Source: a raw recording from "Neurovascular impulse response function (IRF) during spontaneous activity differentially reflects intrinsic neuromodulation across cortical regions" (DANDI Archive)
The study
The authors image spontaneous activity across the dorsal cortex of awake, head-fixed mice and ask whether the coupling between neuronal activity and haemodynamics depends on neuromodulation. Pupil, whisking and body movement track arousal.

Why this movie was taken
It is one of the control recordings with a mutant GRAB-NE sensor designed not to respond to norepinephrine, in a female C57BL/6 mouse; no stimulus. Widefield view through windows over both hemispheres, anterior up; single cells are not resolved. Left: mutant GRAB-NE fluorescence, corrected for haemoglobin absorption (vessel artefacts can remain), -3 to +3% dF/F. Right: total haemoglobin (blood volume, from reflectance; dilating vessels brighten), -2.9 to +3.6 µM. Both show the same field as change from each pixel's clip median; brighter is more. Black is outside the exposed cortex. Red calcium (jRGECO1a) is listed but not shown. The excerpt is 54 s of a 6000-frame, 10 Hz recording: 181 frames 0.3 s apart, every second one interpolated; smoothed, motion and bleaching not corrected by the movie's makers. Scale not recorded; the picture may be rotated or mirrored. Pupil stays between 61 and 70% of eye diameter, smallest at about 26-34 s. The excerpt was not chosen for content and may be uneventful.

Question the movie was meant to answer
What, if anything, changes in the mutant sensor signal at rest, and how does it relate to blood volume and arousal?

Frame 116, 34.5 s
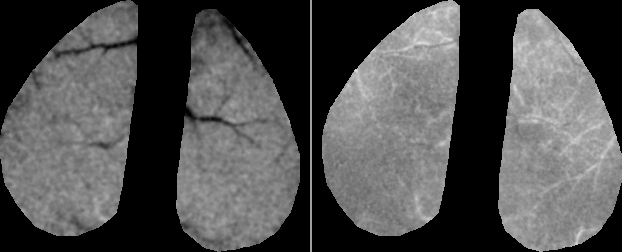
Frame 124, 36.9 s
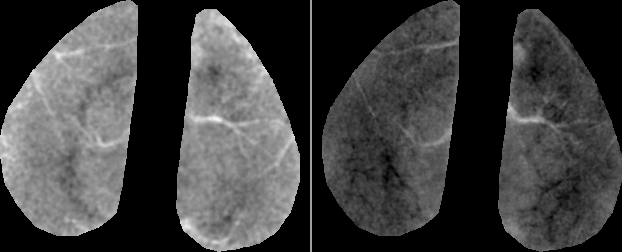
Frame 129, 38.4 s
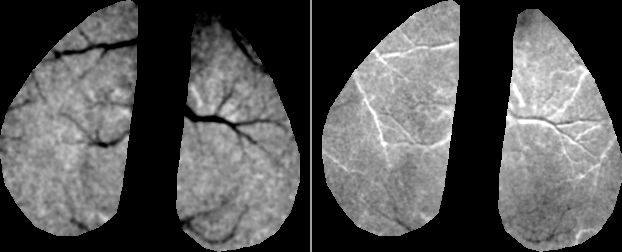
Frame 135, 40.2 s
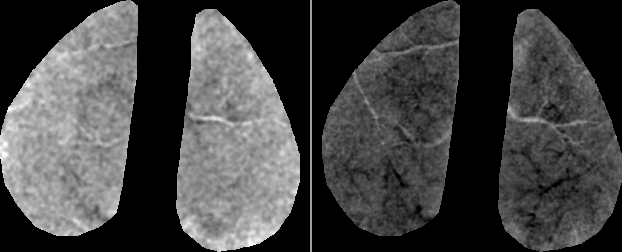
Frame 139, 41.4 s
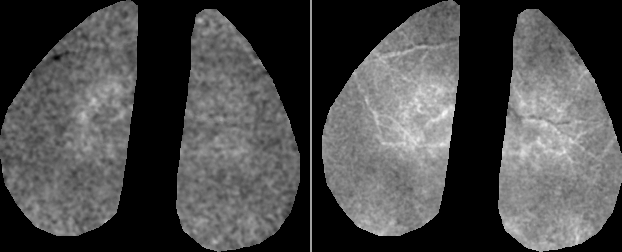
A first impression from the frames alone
A sensor designed not to bind norepinephrine still follows slow arousal. Seen: the sensor sinks across lateral and anterior as well as medial tissue while the pupil is smallest and the mouse quiet, and is raised during and after the strongest movement. The notes give r about 0.67 with pupil for 2 s averages, against about -0.16 for cortex-wide blood volume, unchanged after removing mean blood. Known: GFP widefield signals also change at locomotion onset in other mice. Inference: a non-ligand component (flavin metabolism, haemoglobin oxygenation, residual absorption or movement) could contaminate arousal-linked signals in the working sensor. There are few independent arousal swings, and the last seconds break the pattern with a wide pupil and a dim sensor.

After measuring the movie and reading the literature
Norepinephrine-blind sensor still brightens with wider pupils
A fluorescent sensor altered so that it should not detect norepinephrine still brightened and dimmed across the cortex with pupil size in four of four one-minute control clips from two mice, for a reason these clips cannot settle.

Not run, for lack of data: oxy/deoxyhaemoglobin regression, GFP-only or uninfected mice, drug tests, axial focus, full 600 s recordings. One test that was run, removal of haemoglobin spatial patterns, came out partly against a blood-independent signal.

The mutant GRAB-NE sensor should be blind to norepinephrine, so at rest it should not follow arousal. In the main clip it sinks to -0.43% dF/F while the pupil is smallest (26-34 s) and rises to +0.60% during the strongest movement (44-48 s); r = 0.69. At 48-54 s the pattern breaks: wide pupil, dim sensor. Most of this clip's evidence is one long dip, so the repeat matters more. Four of four mutant clips, from only two mice, are positive (0.69, 0.84, 0.87, 0.51). Three of four survive detrending, first differences are positive in four of four, and the true pairing of sensor with pupil ranks first of 24. Interpolated frames, clipped pixels and a linear or quadratic drift do not produce it in the main clip. Axial focus and unmeasured slow drift remain possible.

Is it blood? Mean blood volume follows pupil in only one of four clips. Locally, where blood volume is unrelated to pupil, or falls as the pupil widens, the sensor still rises in four of four clips; with detrending this is clear in three and weak in one. A simple blood-volume residual should change sign with the blood. Yet in three of four clips a medial-versus-frontal haemoglobin pattern itself follows pupil. Removing two such patterns leaves 0.38, 0.35, 0.35 and 0.53, beyond surrogates in two of four. Two arousal responses with one time course would look like this; so would oxygenation or pathlength errors. The cause is therefore untested: residual haemodynamics is my leading single account, metabolic fluorescence second.

Residual ligand binding looks less likely: mutants peak near zero lag in four of four, working sensors near +1.5 s in two of two, with pupil known only in 2 s bins. The mutant effect per pupil point overlaps the smaller working-sensor one, which is a caution, not an estimate, across different mice.

The kind is known. GFP responds to locomotion and widefield GRAB-NE1m resembled GFP (PMC12119086), while two other studies' controls found no movement-locked change. Left as new is the spontaneous pupil relation of a ligand-blind GRAB after haemoglobin correction. The source paper could not be read and may plot it. Verdict: observation confirmed in these clips; contamination partly supported; physical source unresolved.

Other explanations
Percentages are my judgement; (a) and (b) together are the best explanation.
(a) Oxy/deoxyhaemoglobin residual or wrong pathlength, about 45%. For: component regression, and published GFP signals attributed to occlusion. Against: insensitivity to local total haemoglobin. Decisive test not available.
(b) Flavoprotein or other metabolic fluorescence, or pH, about 25%. For: broad, near-zero lag (-0.6 to +0.3 s, 4 of 4 clips); flavoprotein signals are measurable in awake cortex. Against: widefield responses were greatly attenuated or absent without a fluorophore in another laboratory. Not tested here.
(c) Motion or focus, about 15%. For: vessel-shaped artefacts; shift proxies correlate with pupil in some clips; shift plus vessel-brightness proxies reduce rec_16137721 to 0.13. Against: r 0.56, 0.66, 0.69, 0.54 after signed shift, 0.66, 0.77, 0.76, 0.46 after shift size; an injected shift was tracked (r 0.99-1.00) and did not change the mean-pupil r. Axial focus untested.
(d) Residual ligand binding, about 8%. Against: mutants peak near zero lag (4 of 4), working sensors near +1.5 s (2 of 2; a check, pupil in 2 s bins). No drug test.
(e) Chance or shared slow drift, about 5%. Against: first of 24 pairings, first differences 4 of 4. For: mismatched pairs average 0.23 and reach 0.65.
(f) Illumination leak, about 2%: more light should shrink the pupil, the wrong sign (inference).

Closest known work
Nearest: PMC12119086 (opened). GFP in mouse cortex brightens at locomotion onset in two-photon (about 1%) and responds in widefield; widefield GRAB-NE1m responses resembled GFP; attributed mainly to haemodynamic occlusion. Same: non-ligand signals mimic GRAB-NE during behaviour. Left as new: a ligand-blind GRAB, spontaneous pupil changes, after the authors' haemoglobin correction, with a local blood-volume test; 4 clips, 2 mice. It cites Ocana-Santero et al. 2024 for 5-HT sensors (not opened).
PMC13251989 (opened): photometry GFP controls lacked twitch- and whisk-aligned signals but showed non-specific signal later after sensory stimuli; partly contrary.
PMC10238096 (opened): mCherry axons and autofluorescent blebs showed no change at whisking or walking; contrary, at axon scale.
PMC11177117 (opened): widefield correction from oxy- and deoxyhaemoglobin with assumed pathlengths; no mutant test in the passages read; that the present data used this system is inference.
PMC5759369 (opened): corrected flavoprotein signals in awake mice, sensory stimulation, not arousal.
PMC9352348 (opened): GRAB-NE with pupil in runs and startle; no mutant control in the passages read.
PMC5883328 (opened): voltage imaging; haemodynamic signals correlate uniformly with running.

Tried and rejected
Against my reading: removing two haemoglobin components leaves 0.38, 0.35, 0.35, 0.53, beyond surrogates in 2 of 4. Eight leave 0.23, 0.29, 0.01, 0.09, though time-shifted ones also cut r (0.36, 0.71, 0.79, 0.33). Cross-validated residuals after two components keep 0.43, 0.45, 0.35, 0.54. rec_16137718 is marginal after detrending (p 0.064), and its detrended local test is weak (0.29, 0.15); its halves are 0.25 and 0.45, and the second half of rec_16137721 is 0.39. Shift plus vessel-amplitude proxies leave 0.57, 0.13, 0.67, 0.57. In rec_16137721 blood volume itself follows pupil (0.53), and lagged mean-haemoglobin removal takes 0.84 to 0.56; motion, haemoglobin and behaviour together leave 0.21, 0.00, 0.39, 0.48. That set includes high-pass RMS of the sensor channel, which alone leaves 0.23, 0.09, 0.53, 0.39; I judged it over-control because it is computed from the sensor image and correlates 0.71-0.96 with its mean, but real motion could be inside it. The haemoglobin-channel version leaves 0.70, 0.64, 0.80, 0.58. The main clip's sensor slope map correlates 0.50 with the haemoglobin SD map, and 0.80 in rec_16137721, so amplitude is larger where blood fluctuates more. Mismatched pairs reach 0.65 and reversed pupil 0.55. Working-sensor first differences do not follow pupil (0.06, 0.15), as expected if that sensor lags, but n = 2.
Error corrected: a wrong panel offset gave 6.5% false black pixels.

